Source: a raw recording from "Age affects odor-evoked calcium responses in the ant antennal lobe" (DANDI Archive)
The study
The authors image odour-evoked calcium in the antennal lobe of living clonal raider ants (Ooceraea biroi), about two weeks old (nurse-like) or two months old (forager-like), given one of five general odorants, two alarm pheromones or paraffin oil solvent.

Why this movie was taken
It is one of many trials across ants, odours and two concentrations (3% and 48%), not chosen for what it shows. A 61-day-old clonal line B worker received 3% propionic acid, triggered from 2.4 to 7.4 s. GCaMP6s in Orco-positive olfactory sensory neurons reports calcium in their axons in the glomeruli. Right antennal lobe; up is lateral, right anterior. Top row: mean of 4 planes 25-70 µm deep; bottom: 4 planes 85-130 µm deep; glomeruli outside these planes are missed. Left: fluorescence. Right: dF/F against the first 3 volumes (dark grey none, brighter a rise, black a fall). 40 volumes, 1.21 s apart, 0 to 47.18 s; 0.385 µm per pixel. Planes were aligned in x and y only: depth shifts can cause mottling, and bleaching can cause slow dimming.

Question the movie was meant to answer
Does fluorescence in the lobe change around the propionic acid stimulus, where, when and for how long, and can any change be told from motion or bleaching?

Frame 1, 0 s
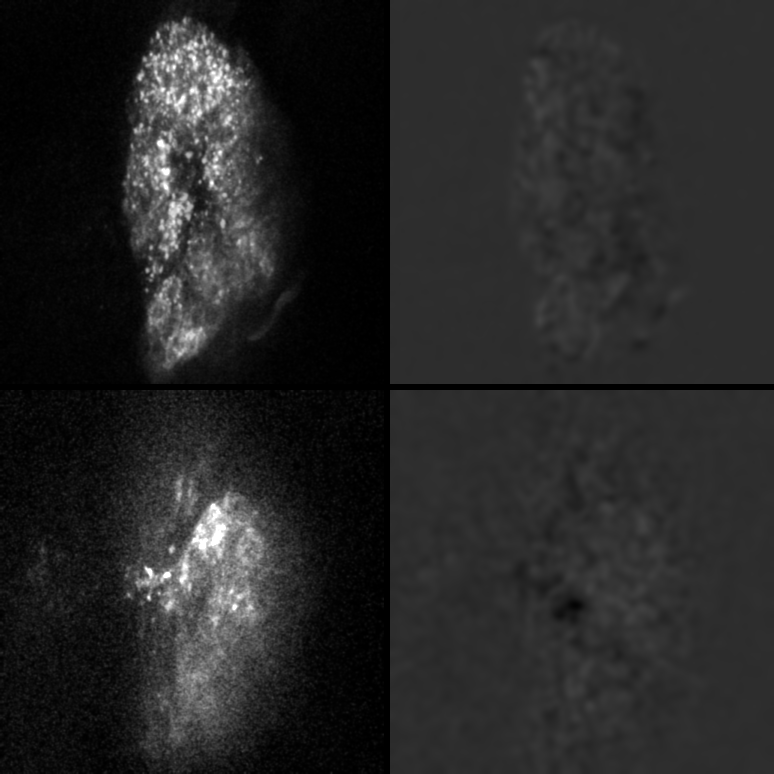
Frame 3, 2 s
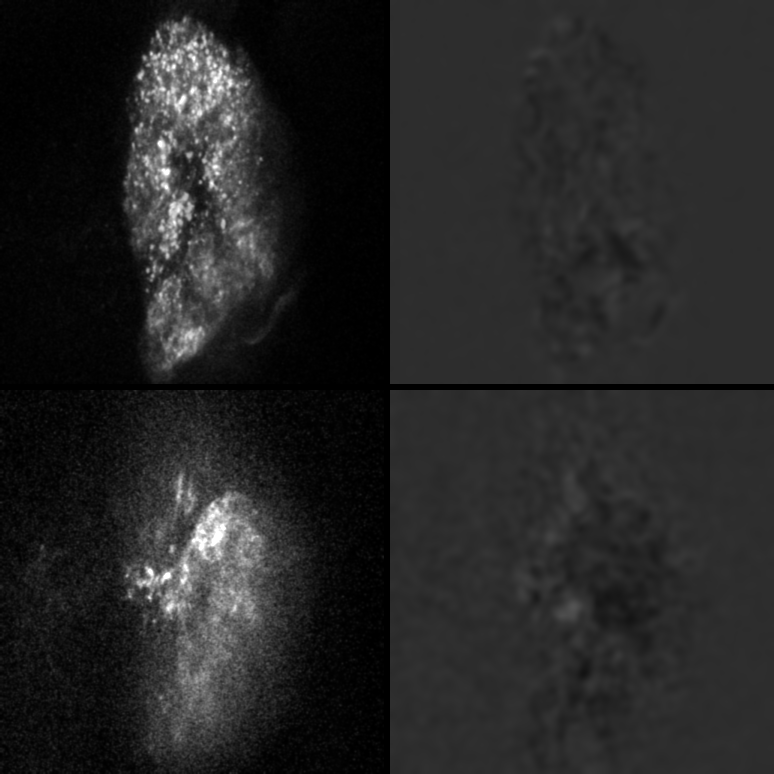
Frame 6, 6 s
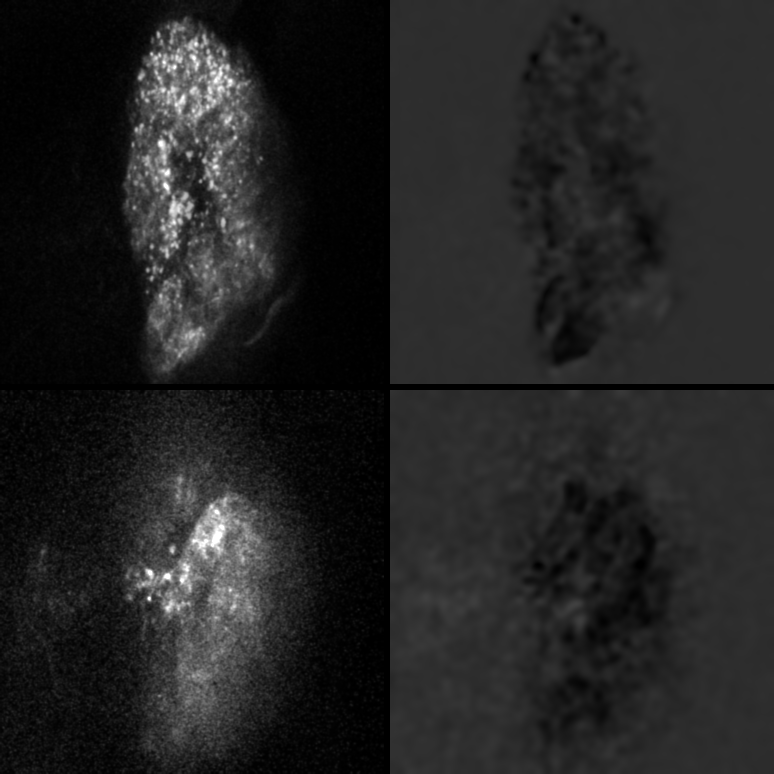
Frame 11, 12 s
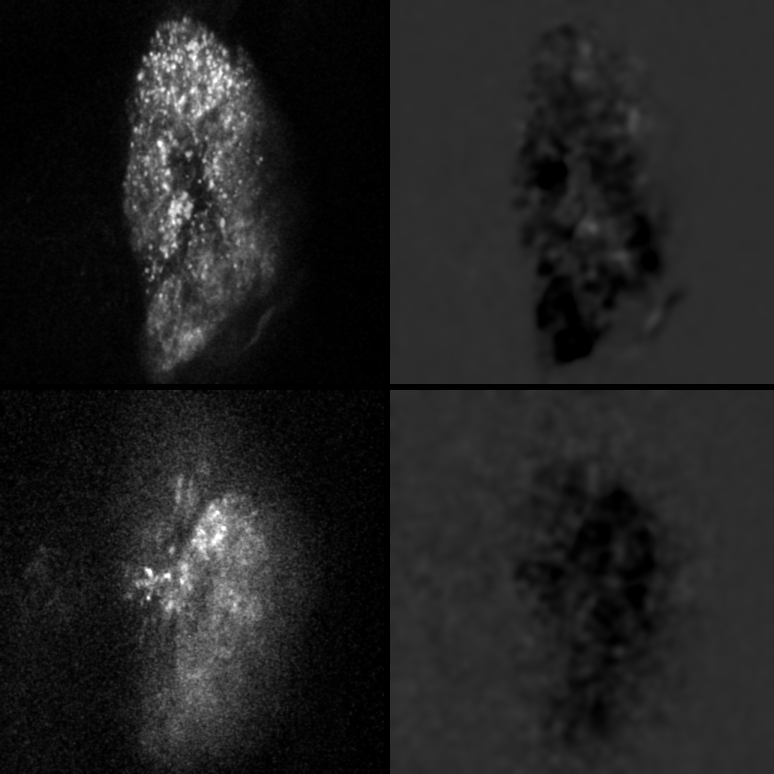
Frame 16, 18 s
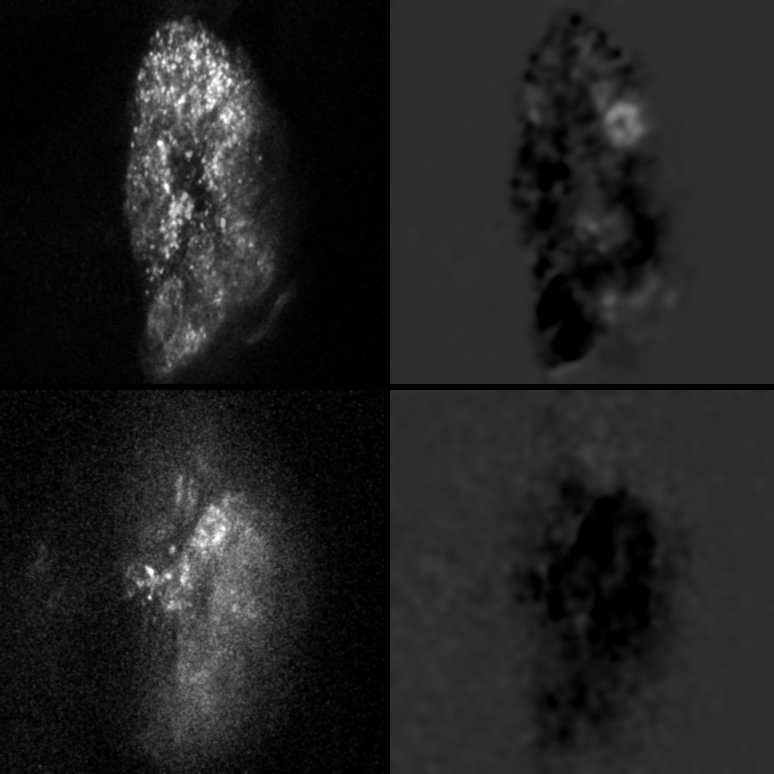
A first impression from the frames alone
Discrete glomerulus-shaped units darken during and after the odour. Frames: the medial tip is already darker at 4 s, just after the trigger. The compact posterior unit stands out by 7-8 s, and by 12-13 s these areas are about 25-35% below baseline with sharp rounded borders and a thin boundary between the two medial units. Puncta stay largely in place. Established: odorants can suppress constitutive receptor firing in flies, and GABA can inhibit sensory terminals presynaptically. Inference: a lasting negative response in specific glomeruli is plausible, and an analysis that scores only positive dF/F peaks would miss it. The notes report the same posterior and medial falls in the second propionic acid trial, and little dimming of the posterior unit after 3-hexanone.

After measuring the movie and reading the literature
Propionic acid persistently dims one ant smell glomerulus
In one old clonal raider ant, a glomerulus-sized spot in the smell centre lost almost 30% of its calcium-reporter light after a puff of propionic acid in both available trials, stayed dim for the rest of the recording, and lost only about 4% after a ketone; the cause is untested, but quietening of normally active nerve cells fits best.

What cannot be tested comes first. There is no solvent movie, no second colour and no full set of planes, and the usable comparison is one ant: two propionic acid trials against one of 3-hexanone. All claims below are limited to that.

Sensory neurons that fire at rest can report an odour by falling silent. The first reader saw three dark units and suggested this. One of the three holds up firmly. A compact posterior unit lost 29% and 27% of its light in the two propionic acid trials and 4% after 3-hexanone, while a bright neighbour lost 8-10% in all three. Picking the darkest patches separately in each propionic acid movie recovers the same unit, within about a pixel. Its half-fall came at 5.9 and 7.5 s and it stayed low to the end.

The medial tip is weaker. Its outer part repeats (26% twice, 7% with 3-hexanone) but its edge moves, and motion modes taken from the 3-hexanone movie explain about 40% of its pattern. Its inner part fell only 11% in the repeat, no more than the control. The onset at 4 s coincides with a lobe-wide step and edge motion. Across all automatically found patches, 3 of 5 and 2 of 4 repeat.

Movement and bleaching do not readily explain the posterior unit. It dims without blurring or shifting; motion modes explain 12-16% of its map. Its fall is delayed, and it starts all trials similarly bright. After a smooth trend is removed, the two propionic acid maps still agree (0.39, then 0.52), beyond the largest translated null (0.31), and not before the odour. Against this, the agreement is moderate, and the main and 3-hexanone maps share an early drift (0.43 in frames 2-3). A reproducible odour-linked depth movement remains possible, and the averaged planes would hide it.

I put a real calcium fall in this unit at about 65%. Whether the receptor is blocked or local inhibition acts on the terminals is untested. No other ant confirms it: one has a similar patch without established homology, another is unreadable.

The kind is known. In flies, propanoic acid gives negative responses in some glomeruli of Orco-labelled axons. The source paper reports very small negative deflections in two glomeruli of young ants. What may be new is the size and duration, which a count of positive peaks in maximum projections would miss. It is a modest case, to be decided by this ant's paraffin oil and third propionic acid recordings with all 33 planes.

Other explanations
1. Depth drift or movement, about 20% as whole cause of the posterior fall, higher for the tip. For: lobe mottling, frame 4 step, shared early drift with 3-hexanone, r falling late in tip A (0.81), tip fits of 37-44%. Against: the posterior pattern is dimmed rather than blurred or displaced and motion modes fit 12-16%. A depth movement produced reproducibly by propionic acid is not excluded, since only 3-hexanone motion was available as a model.
2. Bleaching, about 5% as main cause, but likely part of the lobe-wide fall. Against: sigmoid onset, posterior starting brightness recovers or is unaffected (trial order unknown), 3-hexanone posterior loss only 4-7%.
3. GCaMP pH effect of an acid, about 5%. Against: odour reaches antennae, not axon endings; the fall is local (inference).
4. Decay of activity left by a preceding stimulus, about 5%. Not testable without trial order; baseline is 2.4 s. Against: similar timing in both trials.
5. Air or solvent effect: not seen with 3-hexanone, yet a true solvent trial could not be run.

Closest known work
PMC5960692 (opened, passages), the nearest: Drosophila ORN axons (Orco-Gal4) and PN dendrites, GCaMP1.3; acetic and propanoic acid 'induced negative responses in some glomeruli during the stimulus', sometimes followed by positive off responses. Same odour, neuron class and sign. Left as new: an ant, about -0.28 in one unit, and a fall lasting over 30 s after the pulse.
PMC11265976 (source, opened): very small propionic acid negative deflection in G2/G3 of young ants, declining with age. Same species, reporter and odour; differs in size, age, plotted dose and perhaps glomerulus.
PMC5676773 (opened, passages): odours inhibit basal firing of Drosophila OSNs by reducing constitutive receptor activity, confirmed with GCaMP6m in glomeruli. A candidate mechanism, other odours.
PMC2841603 (listed in a check, not opened): Camponotus fellah antennal lobe imaging; negatives not checked.
PMC13733831 (only its abstract was available): spontaneous calcium activity in developing O. biroi OSNs, pupae rather than adults.

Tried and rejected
'Three discrete units': only the posterior one is firm; tip A does not exceed control in the repeat. Onset at 4 s at the tip: rejected. Sharp boundary between medial units: visible, but shaped by 4 px smoothing and the -25% black clip, so not used. Could processing have produced it? The dF/F display hardens borders and clips, but the posterior fall was measured on rebuilt raw-scale intensity, so display is not the source. Averaging 4 planes 15 um apart cannot create a dimming at fixed depth, but hides depth motion and cannot show in which plane it lies. The 3-volume baseline, with frame 1 the brightest, could exaggerate falls slightly (posterior +0.03 to -0.03 in the main baseline). A posterior-side zone in the repeat (y,x 228,155) at -0.27 is -0.01 in the main movie and -0.07 with 3-hexanone: does not repeat. Other ants: rec_16044163 has a posterior dark patch (-0.24 at frame 13, r=0.97) among unstable ones, no homology; rec_16038355 has motion in its baseline; rec_16042909 is motion-mottled from frame 9. Exponential versus sigmoid undecided for tip B in main. A late bright unit (+0.64 main, +0.43 repeat, -0.16 with 3-hexanone) also repeats, a separate observation.

